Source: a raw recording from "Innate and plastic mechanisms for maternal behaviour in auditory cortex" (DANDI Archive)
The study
Virgin female mice can learn to retrieve isolated pups while co-housed with a mother and litter. The authors imaged calcium in excitatory or inhibitory neurons of auditory cortex while playing tones, pup distress calls, and calls morphed faster or slower, to ask how much sensitivity to calls is innate and how experience and oxytocin shape it.

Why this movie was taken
It is one of many recordings made before co-housing and after retrieval began. This C57BL/6 female was co-housed while slowed calls were played, and imaged 24 h after she first retrieved. Prototypical calls (commonest interval between syllables; j8a) and non-prototypical calls (j1a, j3a) were played; sound times are not stored. In vivo two-photon imaging, one grey panel: a calcium indicator (type not recorded) in excitatory neurons; brighter means more calcium, which rises with firing. Raw frames 685-918 of 1220, about 0.26 s apart; clip 0 to 58.62 s. A 5-frame (1.3 s) running mean and 1.1-pixel smoothing blur fast, small changes; fine flicker is photon noise. Fixed contrast, no motion or bleaching correction, scale not recorded, orientation possibly rotated or mirrored. The excerpt was not chosen for its content and may be uneventful.

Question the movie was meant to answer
Do excitatory neurons change in brightness while pup calls are played, and which ones and when?

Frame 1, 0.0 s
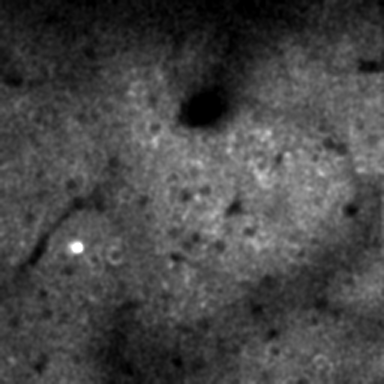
This is auditory cortex of an adult virgin female mouse, where excitatory neurons carry the calcium indicator. When such a neuron fires, voltage-gated channels admit calcium, the indicator brightens within a fraction of a second, and the signal fades as pumps clear the calcium. Sound-driven input normally reaches these cells from thalamus and cortical neighbours while inhibitory neurons limit how many fire, so in auditory cortex generally a call recruits a sparse subset. The experiment asks which cells respond to prototypical and retimed pup calls a day after this female first retrieved.

At this moment most of the tissue looks close to baseline. The diffuse glow is neuropil, the mesh of labelled dendrites and axons, and few cell bodies stand out from it. A few somata appear as faint rings around dark centres, as expected when the indicator stays out of the nucleus; other dark, round spots are probably nuclei, weakly labelled or unlabelled cells, or small vessels. Blood carries no indicator, so a large vessel leaves a black hole with a shadow, and a thinner one runs as a dark branch. One compact, very bright body near that branch could be a strongly active neuron, but also an overfilled, unhealthy cell; only its behaviour over time can help separate these.

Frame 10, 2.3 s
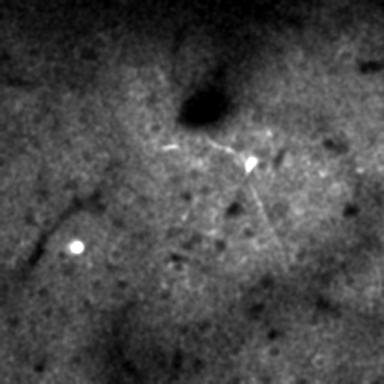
A single excitatory neuron below the large vessel has probably fired a strong burst. It was indistinguishable from neuropil at 1.5 s, but its soma and several thin processes were bright by 2.0 s and brighter still at 2.3 s. Calcium rising along soma and processes together fits action potentials spreading back into dendrites and opening voltage-gated channels there, as known in pyramidal cells. A separate bright segment, roughly in line with the upper process, may be the same dendrite leaving and re-entering the plane.

Fine texture and some ring-shaped somata changed, suggesting a slight depth shift, but much of this preceded the flare, so motion alone explains it poorly. The running mean blurs its exact onset.

No other soma clearly joins this flare, and neuropil is only starting to rise, by 2-3% at 2.3 s; without sound times, a call response and spontaneous firing remain indistinguishable. The bright body near the branching vessel does change: it swells to more than twice its saturated area by 1.3 s and is shrinking by 2.3 s, while a nearby ring-shaped soma fades. A calcium transient or a cell passing through focus could each do this, so it cannot be treated as simply constant and overfilled.

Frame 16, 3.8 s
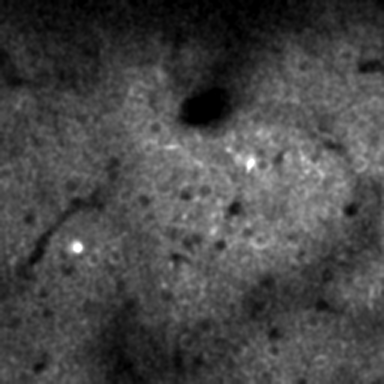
The burst-firing neuron has probably stopped or slowed its firing and is clearing calcium. Its soma looks largest around 2.8-3.1 s, then shrinks to a small bright core by 3.8 s. The lower process is nearly lost by 3.3 s, while the upper one fades later, leaving only fragments. Thin dendrites generally clear calcium faster than somata because they have more pump-bearing membrane per volume, which could explain this order.

Focus drift may exaggerate the decline, though. Ring-shaped somata beside and below this neuron sharpen, and fine texture is replaced. These changes suggest a slightly different depth, so the rings are not convincing new responders. The bright body near the branching vessel also shrinks, from clearance or focus.

The separate segment fades over the same period, which fits a shared cell, but at 3.8 s a faint continuation seems to bend below the upper process, weakening the same-dendrite idea. The neuropil across most of the field brightens by 4-5% at 2.6-3.1 s and is falling by 3.6 s, while dark profiles gain far less. A modest shared input to many labelled processes could do this, as could the depth shift. Only one soma gives a clear transient, so recruitment of strongly firing cells still looks sparse.

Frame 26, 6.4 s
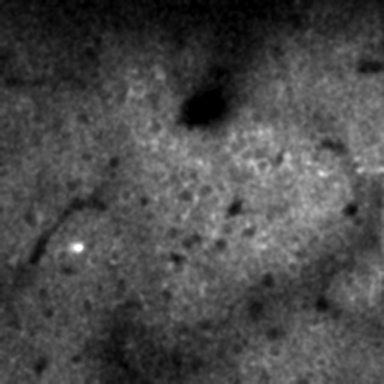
The burst-firing neuron has lost its calcium signal, most simply through clearance with no comparable new burst. Its soma dims progressively: the signal above baseline is about half its saturated peak by 4.4-4.6 s, roughly a quarter by 6.1 s and close to neuropil by 6.4 s. This gradual course fits pumps clearing one load over a few seconds. The plane also changes, with altered vessel outlines, a thin vessel emerging far from the neuron and swapped ring-shaped somata, and the peak was saturated, so the decay time is not the cell's true clearance rate.

A thin process, probably a dendrite, brightens beyond the dark vessel to the right between 5.6 and 6.4 s, where a ring-shaped soma was visible earlier. It may carry calcium from a cell outside the plane, or simply have moved into focus; the lost ring favours focus. The same holds for the ring beside the fading neuron. The compact bright body shrinks and flattens with these shifts, so its change says little about firing.

Neuropil brightens by 3-4% over most of the field at 5.6-6.1 s. Diffuse input to many processes is possible, but so is the depth change. No convincing second soma responds.

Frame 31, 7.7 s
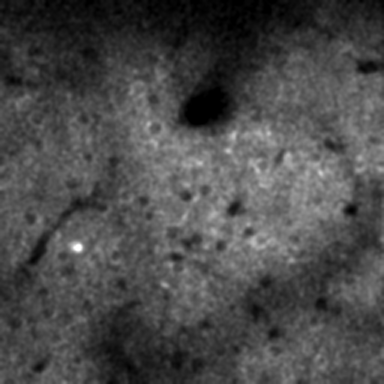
The whole labelled tissue brightens together in this interval, although no individual excitatory soma stands out and the burst-firing cell does not flare again. Neuropil jumps at 6.4-6.7 s to about 9% above its usual level in every part of the field, holds to 7.4 s and is falling by 7.7 s. The running mean turns a brief event into such a plateau, so the rise probably lasted under half a second. It began so abruptly that only part of one scanned frame shows it. A synchronous volley of input to many processes could contribute, but indicator signals usually rise and fade more slowly, so a jolt of the tissue or a change in excitation is at least as likely. Without sound times it cannot be called a population response.

The process beyond the right-hand vessel loses brightness gradually, still distinct at 7.2 s but faint and broken by 7.7 s. It came and went as vessel outlines shifted, which favours focus over a calcium transient. The compact bright body regains a rounder shape at the same time.

A ring-shaped soma emerges just below and left of the large vessel from about 7.2 s, with a dark, probably nuclear, centre. It and another ring in the lower-right tissue are probably cells entering the plane. A small bright spot in the lower tissue is ambiguous between focus and weak local calcium.

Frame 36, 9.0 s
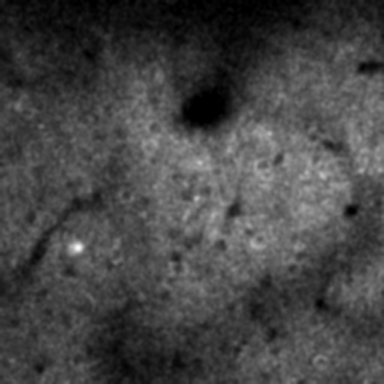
The excitatory neurons still give no convincing sign of firing, and the burst-firing cell does not flare again. The tissue-wide brightening collapses by 8.2 s, within two or three frames. This is the running mean releasing a brief event rather than slow calcium clearance.

Instead, a slightly different layer of tissue comes into the plane. Ring-shaped somata sharpen on the right-hand side of the central tissue, below it, in the far lower-right tissue, and beside the tip of the branching vessel. The ring below and left of the large vessel, meanwhile, fades. A synchronous response could brighten several cells, but it would not also blunt the vessel's fork, lose the far-left stub and erase many of the dark round profiles, so these rings are probably cells entering focus.

The compact bright body becomes broader and softer by 9.0 s, most clearly in the last step. A soma slipping partly out of focus would do this, so its dimmer core is not evidence of calcium clearance. The small spot in the lower tissue also disappears, which leaves its origin unresolved. Neuropil stays near baseline after 8.2 s.

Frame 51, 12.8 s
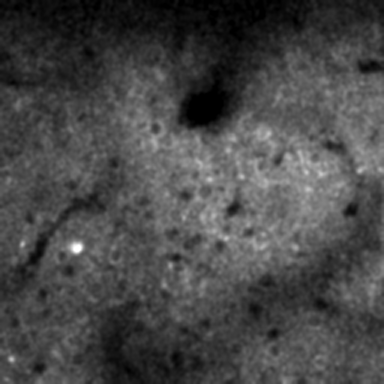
The excitatory neurons again show no convincing somatic burst, and the burst-firing cell stays quiet. Two small structures do brighten, one across the branching vessel from the compact bright body and one in the far lower-left tissue. Both are noticeable at 11.5 s and clear at 12.3 s; the lower one is dimmer by 12.8 s. Their size suggests processes cut by the plane rather than whole somata. Calcium entry is possible, but so is focus. Many dark, probably nuclear, profiles had already returned by 10.8 s, so the main depth change partly precedes the spots, leaving calcium a real possibility. However, fine parallel processes appear in the right-central tissue at 12.3-12.8 s and the far-left vessel stub is back by 12.8 s, so the plane was probably still shifting.

The compact body is broadest and dimmest at 9.7 s, tightens by 10.8 s and is bright again by 12.8 s, tracking focus rather than a burst. Neuropil shows no shared rise, so no population response is evident.

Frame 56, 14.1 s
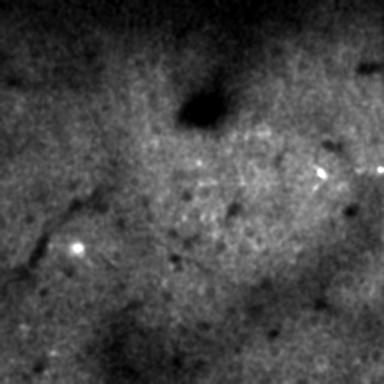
One or two excitatory neurons have probably begun firing in the right-hand tissue. Just inside the curved vessel there, an elongated structure is barely visible at 13.6 s, bright at 13.8 s and brighter at 14.1 s, when a short piece appears beside it. It is smaller than the ring-shaped somata, so it may be a thick dendrite, or a soma only grazed by the plane. Across that vessel, a faint spot that was already present brightens at nearly the same time, through shared input, membership of the same cell, or chance.

Depth also changes from about 13.3 s: dark profiles blur, the ring beside the large vessel fades and fine horizontal fibres emerge. Focus could therefore contribute, but at other times with similar surrounding texture the structure stays dark, which favours calcium entry. Small spots also light up briefly in the central tissue around 13.3 s and, from about 13.6 s, in the far lower-left tissue. They are too small to be whole somata and could be processes carrying calcium or entering focus.

The two small spots noted at 12.8 s had largely faded by 13.1-13.3 s, while the plane still looked similar, which modestly strengthens a brief calcium signal for them. Neuropil rises by only about 2%, so any recruitment remains sparse.

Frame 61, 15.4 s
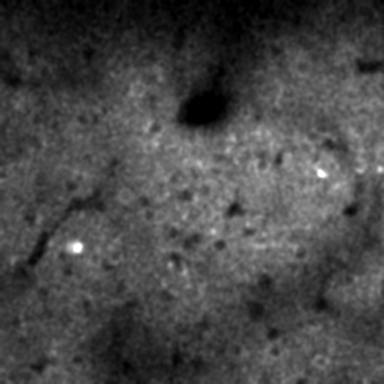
The putative active neuron in the right-hand tissue has probably stopped its burst and begun clearing calcium. Its short side process strengthens at 14.3-14.6 s with the bright body, weakens by 15.1 s and is lost by 15.4 s, when the body has also shrunk to a compact core. Shared timing and converging orientation suggest a small soma or thick dendrite with branches. Thin branches fading first fits their faster calcium clearance, though depth again changes: dark profiles sharpen from 14.8 s while the body is still bright, so focus alone explains its brightness less well.

The spot across the vessel also dims between 15.1 and 15.4 s, strengthening shared input or a shared cell, or common displacement. The plateau lasts about as long as the running mean, so the underlying event could be much briefer, and the decay is not a true clearance rate.

Two small spots in the far lower-left tissue, one with a thin process, are bright at 14.3-14.8 s and nearly gone by 15.4 s. They may be processes with a brief calcium load, though the plane was moving. Parallel fibres below the right-hand area probably enter focus. The compact bright body enlarges around 14.3-14.6 s with the depth change, neuropil rises by no more than 2-3%, and recruitment remains sparse.

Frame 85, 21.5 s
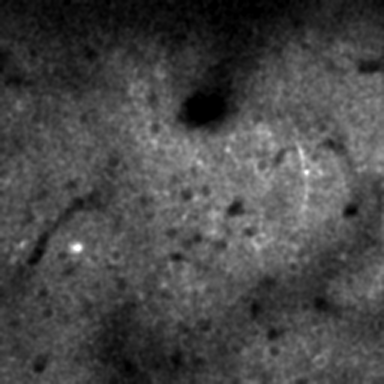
A different thin process in the right-hand tissue has probably filled with calcium by 21.5 s, after a quiet stretch. It was not visible at 20.5 s, yet now runs as a long, gently curved line inside the curved vessel, with a bright bead midway. Lighting up along its length fits spikes spreading through a dendrite or axon; the bead could be a branch point, swelling or crossing process. No parent soma is visible. Depth also shifts, and fine vessel outlines change, but a similar vessel arch at 18.4 s came without a comparable line, which modestly favours calcium over focus.

The earlier active structure nearby continued to clear, small at 16.4 s and barely visible by 17.4-18.4 s. The new bead lies just beside its former position, so a shared cell is possible but unproven. Across the branching vessel from the compact body, a small spot reappears near the site noted at 12.8 s, perhaps through renewed calcium entry or focus. Neuropil shows no shared rise.

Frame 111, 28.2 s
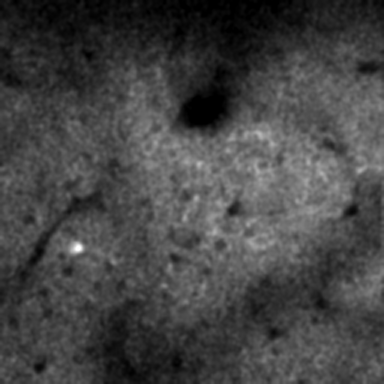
A further excitatory neuron in the right-hand tissue probably fired briefly around 24.8 s. Its soma appears just inside the top of the curved vessel as a bright rim around a dark, probably nuclear, centre, with a thin process rising from it and fainter fragments below. It is absent at 23.8 s and gone by 25.9 s. Soma and process brightening together fits spikes invading the dendrite. Focus also shifts, but no other ring brightens comparably, which favours calcium entry.

The beaded process is already lost by 22.5 s. The tissue at 25.9 s closely resembles that at 21.5 s, yet lacks the process, which strengthens a brief calcium signal over focus. Its upper end lay near the new soma, so a shared cell is possible but untested.

By 28.2 s the plane has shifted again: dark profiles blur and fine parallel fibres emerge, so these need not be active. Neuropil shows no shared rise; recruitment stays sparse, and without sound times no call response can be assigned.

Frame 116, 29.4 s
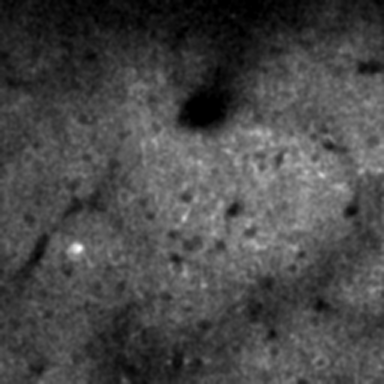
The excitatory neurons show no convincing new somatic burst, and most changes come from a different layer entering the plane. Dark, probably nuclear, profiles sharpen across the central tissue from 28.9 s, while the branching vessel breaks up and its fork re-emerges. The fine parallel fibres fade by about 28.9 s as this happens, which supports the earlier view that they were in focus rather than active. The pale ring in the lower central tissue also dissolves, and a ring-shaped soma sharpens in the far lower-right tissue, probably for the same reason.

Short pieces of process just inside the curved right-hand vessel brighten at 28.9-29.2 s, near where the beaded process and brief soma appeared. Weak calcium entry into the same dendrites is possible, but they strengthen with the depth change and no soma accompanies them, so focus explains them at least as well. A thin segment in the central tissue sharpens similarly. Neuropil dips by nearly 3% at 28.2-28.4 s and by 29.4 s is about 3% above its usual level over most of the field. Changing depth could produce this swing, so it is weak evidence for shared input.

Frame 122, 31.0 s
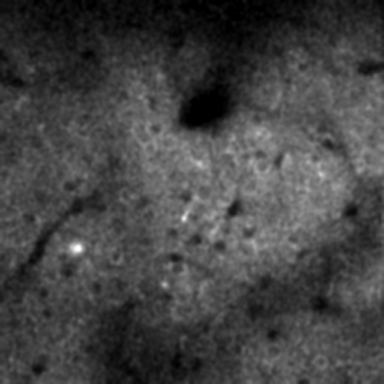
The excitatory neurons again show no convincing somatic burst, although a thin process in the central tissue is probably carrying calcium. This process, already visible at 29.4 s, keeps a bright lower end throughout and looks longer and more distinct by 30.7-31.0 s. Calcium entry along a dendrite could do this, but a process running obliquely through a moving plane could too. The branching vessel rejoins into a continuous dark line from about 30.2 s, so the depth is still changing.

Two other structures follow different courses. A curved process in the lower right of the central tissue is clearest at 29.7-29.9 s, then breaks up and is nearly lost by 31.0 s. A small spot in the lower central tissue emerges at 29.7 s, is brightest around 30.2-30.7 s and then softens. Their different timing does not indicate shared recruitment, and either could be focus or local calcium. The pieces inside the right-hand vessel largely fade with the depth change, adding to the case for focus there.

Neuropil brightens by about 5% over most of the field at 29.7 s, then falls to about 4% below its usual level by 31.0 s. The central process gains signal while this glow falls, so it is not following the general change. The glow itself could reflect diffuse input, changing depth or both.

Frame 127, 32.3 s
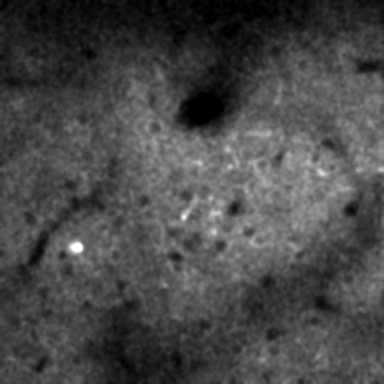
Several thin processes brighten across the central and right-hand tissue, but the excitatory neurons still show no clear somatic burst. A short horizontal segment just right of and below the large vessel emerges by 31.7 s. A cluster of small spots beside the central process and the pieces inside the curved vessel strengthen mainly at 32.0-32.3 s. Neuropil swings with them, from about 6% below its usual level at 31.2 s to nearly 4% above it at 32.3 s over most of the field. Dendrites and axons sharing an input could take up calcium together, the pattern a weak call response might give. However, the far-left vessel changes outline by 31.7 s, the branching vessel's lower end retracts and the ring-shaped soma near the compact body fades, so a layer richer in bright processes may have moved into the plane. Focus explains much of this, without excluding calcium.

The central process has strengthened slowly since 29.4 s and is still bright. Several frames with similar surrounding texture show it dimmer, so a lasting calcium load in this process is more likely than a stably bright structure. The compact body also brightens, consistent with its earlier dependence on focus. The lower central spot is nearly lost by 31.5 s.

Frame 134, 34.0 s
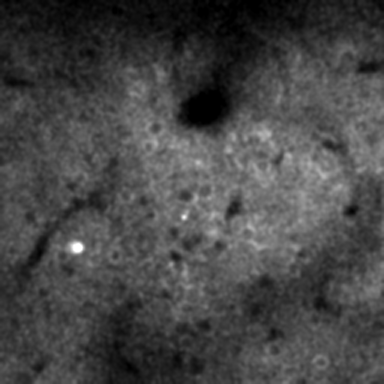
One excitatory neuron in the lower right of the central tissue has probably taken up calcium, though it gives no saturating burst. Its dark, probably nuclear, centre gains a bright rim from about 32.5-32.8 s, brightest on one side at 33.3-33.5 s, roughly twice its usual brightness there, and much weaker by 34.0 s. At other times with the most similar surrounding texture this rim is dark, which favours cytoplasmic calcium. Yet the plane is moving: the far-left vessel sharpens, the branching vessel's lower end lengthens and a ring-shaped soma emerges in the far lower-right tissue, so focus is not excluded.

The processes that brightened together are mostly fading. The cluster beside the central process is brightest at 33.0 s, persists to about 33.3 s, then weakens, while the pieces inside the curved vessel dim earlier and more gradually. Clearance is possible, but changed vessel outlines leave focus as an alternative. The central process shortens to its bright lower end by 34.0 s, as an oblique process leaving the plane would.

Neuropil is about 5% above its usual level over most of the field at 32.5-33.0 s and back near it by 34.0 s. The rim, the spots and the neuropil could share an input, but dark profiles brighten too, so part of this is depth.

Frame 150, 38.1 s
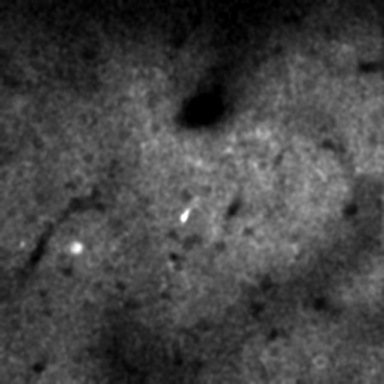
An excitatory neuron in the central tissue has probably just fired, filling its already visible process with calcium. The lower end of this process stays bright to about 35.3 s, weakens by 36.1 s and is faint at 36.9-37.4 s. By 38.1 s it has become a saturated, tapering body with a thin extension toward the large vessel, brighter than at any point since 29.4 s. Its solid, narrow shape suggests a thick dendrite, or a soma grazed by the plane, with spikes spreading along it.

Depth also shifts: dark profiles blur and a ring-shaped soma to the upper right fades by 38.1 s. Focus could contribute, but nearby structures gain nothing comparable, which favours calcium entry.

The small spot across the branching vessel from the compact body is visible again at 36.9 and 38.1 s, with the same ambiguity between calcium and focus as before. Neuropil shows no shared rise and is about 4% below its usual level at 38.1 s, so recruitment remains sparse.

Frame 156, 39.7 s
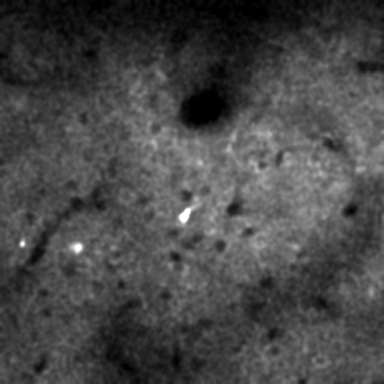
The active neuron in the central tissue is still loaded with calcium, probably from continued or repeated firing. Its saturated part broadens from 38.1 to about 38.9-39.2 s, then holds into 39.7 s as a pear-shaped body tapering into the thin process toward the large vessel. This shape now favours a small or grazed soma with its dendrite over a dendrite alone. Saturation hides the peak and any dark nucleus. Slow clearance could also prolong the signal, and the running mean stretches its rise.

The plane shifts too, with dark profiles sharpening from 38.7 s. Focus may therefore enlarge the body, but its brightness across this change strengthens calcium entry.

The small spot across the branching vessel brightens gradually and becomes intense by 39.2-39.7 s, later than the central cell. A local calcium rise in a process is plausible, though the compact body nearby shrinks and gains a side lobe, so focus remains possible. Neuropil recovers from about 4% below its usual level at 38.4 s to slightly above it by 39.7 s, alongside the depth change, which is too small and slow to show a population response. Recruitment of strongly firing cells stays sparse.

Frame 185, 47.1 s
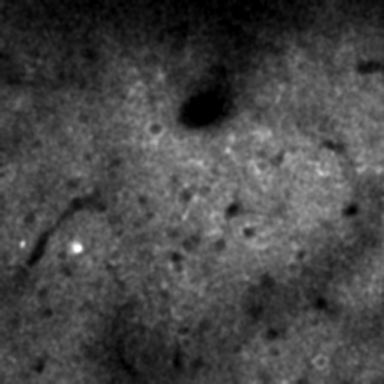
The active neuron in the central tissue has stopped its strong firing and is probably clearing calcium. Its pear-shaped body narrows slightly by 41.0 s, shrinks to a small bright end by 42.2-43.5 s, and by 45.8-47.1 s only the faint, thin process remains. Dark, probably nuclear, profiles blur at 41.0 s and return by 42.2 s, yet the cell dims steadily throughout, which strengthens a real calcium transient over focus. Saturation still hides the true peak and clearance rate.

The small spot across the branching vessel instead comes and goes: gone at 41.0 s, brightest at about 42.5 s, lost by 44.0-44.5 s and back from 46.1 s. The 41.0 s loss coincides with a depth shift, so focus may contribute. However, at 44.5 s the surrounding tissue closely resembles that seen later with the spot bright, and at 42.5 s the spot is much brighter than at other times with a similar plane. Repeated brief calcium events in one process now look more likely than focus alone.

Two small spots in the lower central tissue, at 42.2 and 44.5-45.3 s, stand well above their usual level without an obvious plane change, so brief local calcium is plausible. Curved processes around a dark profile to the lower right emerge by 47.1 s, probably through focus. Neuropil shows no clear shared rise after 41 s.

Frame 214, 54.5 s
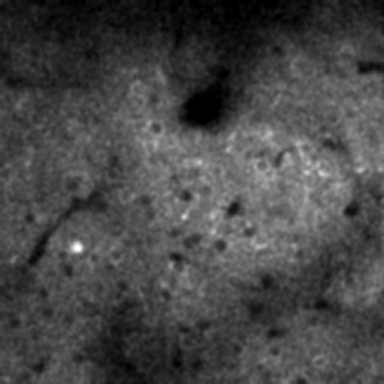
Two excitatory neurons that were active earlier appear to fire again. In the right-hand tissue, an elongated body is absent at 47.1 s but saturated at 48.4 s, with an upper extension and a thin side branch. It shrinks through 49.7-50.7 s, is lost by 52.0 s, then brightens again at 52.2-53.2 s. The return is smaller and lacks an obvious branch, as fewer spikes would give, and only fragments remain by 54.5 s. Position and shape match the structure active at 14.1-15.4 s. The spot across the curved vessel brightens with it both times again, which makes chance less likely and favours a shared cell or input. At other times with a similar plane both can stay dark, so focus alone explains these events poorly.

Between these two events, the burst-firing neuron below the large vessel fires again. Its tapering soma, beside the same ring-shaped cell and in the same place as at 2-5 s, brightens at 50.2-51.2 s and is gone by 52.0 s. The signal is weaker than the first burst and its dendrites hardly show, consistent with fewer spikes. The central process also regains a little signal at 53.2-54.3 s, through weak calcium entry or focus.

Neuropil stays within about 2% of its usual level. Without sound times, the repeated firing cannot be tied to calls.

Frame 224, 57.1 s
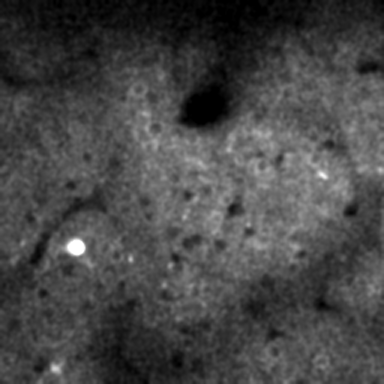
A dendrite or axon in the right-hand tissue has probably refilled with calcium briefly. The long, beaded line inside the curved vessel, resembling the one at 21.5 s, strengthens at 55.0-55.3 s, weakens by 55.8 s and is lost by 56.3 s. The large and branching vessels change little up to 55.8 s, which strengthens calcium entry over focus. The neighbouring structure that fired earlier then reappears as a short, saturated rod at 56.3-56.6 s, smaller by 57.1 s, probably a weaker fourth event. The spot across the curved vessel brightens weakly with it once more.

The compact bright body expands from 56.3 s into a large saturated disc, with faint processes around its lower side by 57.1 s, much as it swelled near 1.3 s. Firing could fill a soma and its dendrites this way, but the branching vessel smooths and a nearby ring-shaped soma fades, so focus remains at least as likely. A spot with fine processes also brightens in the far lower-left tissue by 57.1 s, to about twice its usual level. It stays dark at other times with the most similar surroundings, so calcium entry is the better reading there. A smaller spot appears beyond the ring near the compact body. Neuropil shows no shared rise, so recruitment remains sparse.

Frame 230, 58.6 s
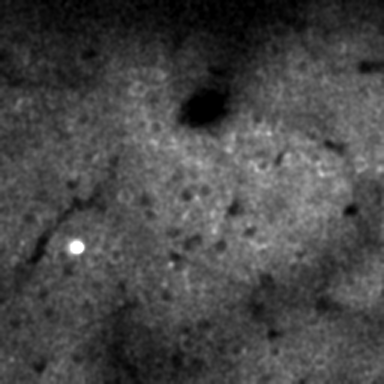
The neuron or thick dendrite in the right-hand tissue has probably cleared calcium after a brief fourth event. Its saturated rod dims by 57.3 s and is nearly lost by 57.6 s, before the branching vessel's fork clearly returns at 57.9-58.1 s, which modestly favours clearance over focus. By 58.6 s, short pieces remain there and a ring appears across the curved vessel, but nearby vessels lengthen too, so these probably entered focus.

The compact body shrinks gradually and loses its lower processes as the fork and the ring-shaped soma near it re-emerge. This supports focus as a cause of its expansion, without excluding firing. The far lower-left spot, probably a process that filled with calcium, narrows to a thin branch and fades by 58.6 s, as clearance would give, although the plane shifts too.

Neuropil rose over most of the field several times in this clip, by about 4-5% near 3, 6, 30 and 33 s and by about 9% in one abrupt step near 7 s, with depth or excitation changes as possible causes. A few excitatory neurons probably fired, most convincingly the burst cell, which fired again near 51 s, the central cell and the right-hand structure active four times, but without sound times none can be called call-responsive.

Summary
Excitatory neurons of this female's auditory cortex admit calcium through voltage-gated channels when they spike, and the indicator reports that rise until pumps clear it. Through 58.6 s most somata stayed near baseline, so strong firing was sparse. A neuron below the large vessel probably burst at 2.0-3.1 s, filling its soma and thin processes, and fired again more weakly at 50.2-51.2 s. In the right-hand tissue, an elongated structure probably fired at 13.8-15.1, 48.4, 52.2-53.2 s and, most weakly, 56.3 s. A beaded process nearby brightened at 21.5 s and 55.0 s, and a ring-shaped soma at 24.8 s. A central process gained signal slowly from about 29.4 s, filled strongly from about 38.1 s, held its load past 39.7 s and dimmed to a thin process by 45.8-47.1 s. The neuropil was not flat: it rose by about 4-5% over most of the field near 3, 6, 30 and 33 s, and by about 9% in one abrupt, sub-second step near 7 s. Vessel outlines, dark nuclei and ring-shaped somata repeatedly changed together, showing that the imaged layer moved, so many small brightenings, the neuropil swings and the decay times cannot be read as calcium alone.

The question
The movie answers it only partly. A few excitatory neurons probably changed brightness: the cell below the large vessel (2.0-3.1 and 50.2-51.2 s), the central neuron (38.1-43.5 s) and the repeatedly active right-hand structure (13.8-15.1, 48.4, 52.2-53.2 and 56.3 s). The brief soma at 24.8 s and the rim of a cell at 33.3-33.5 s are less secure. Of the frames shown again, 38.1 s shows the central event best, while 28.2 s and 58.6 s show it absent. Whether calls caused any of this is not answered: sound times are missing, the neuropil rises may be movement or excitation changes rather than population responses, and spontaneous firing would look the same. Prototypical and retimed calls cannot be compared.

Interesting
1. The right-hand structure and a spot across the curved vessel brightened together four times, around 14, 48, 53 and 56 s, and once more in another recording of this field. They could be parts of one neuron or share input. Confidence is fairly high that they covary, since both can stay dark when the surrounding plane looks similar, but low on why. Volumetric imaging with a calcium-insensitive second label would trace connection and correct for depth.

2. The central neuron stayed loaded for several seconds, and its process gained signal before the main event. This could mean sustained firing, repeated bursts or slow clearance in an indicator-rich cell. The rise is fairly secure; its cause is a guess. Targeted electrical recording during imaging would separate these.

3. The compact body stayed bright throughout, softened at 9.0 s and swelled to a large saturated disc near 1.3 s and again near 57 s. Depth changes accompany much of this, but firing is not excluded. It may be overfilled and unhealthy: in other cortex, neurons whose nuclei fill with a GCaMP indicator respond less (PMC9699699). Confidence is low. Depth stacks, lower gain and repeat imaging over days, checking for nuclear filling and lost transients, would test this.

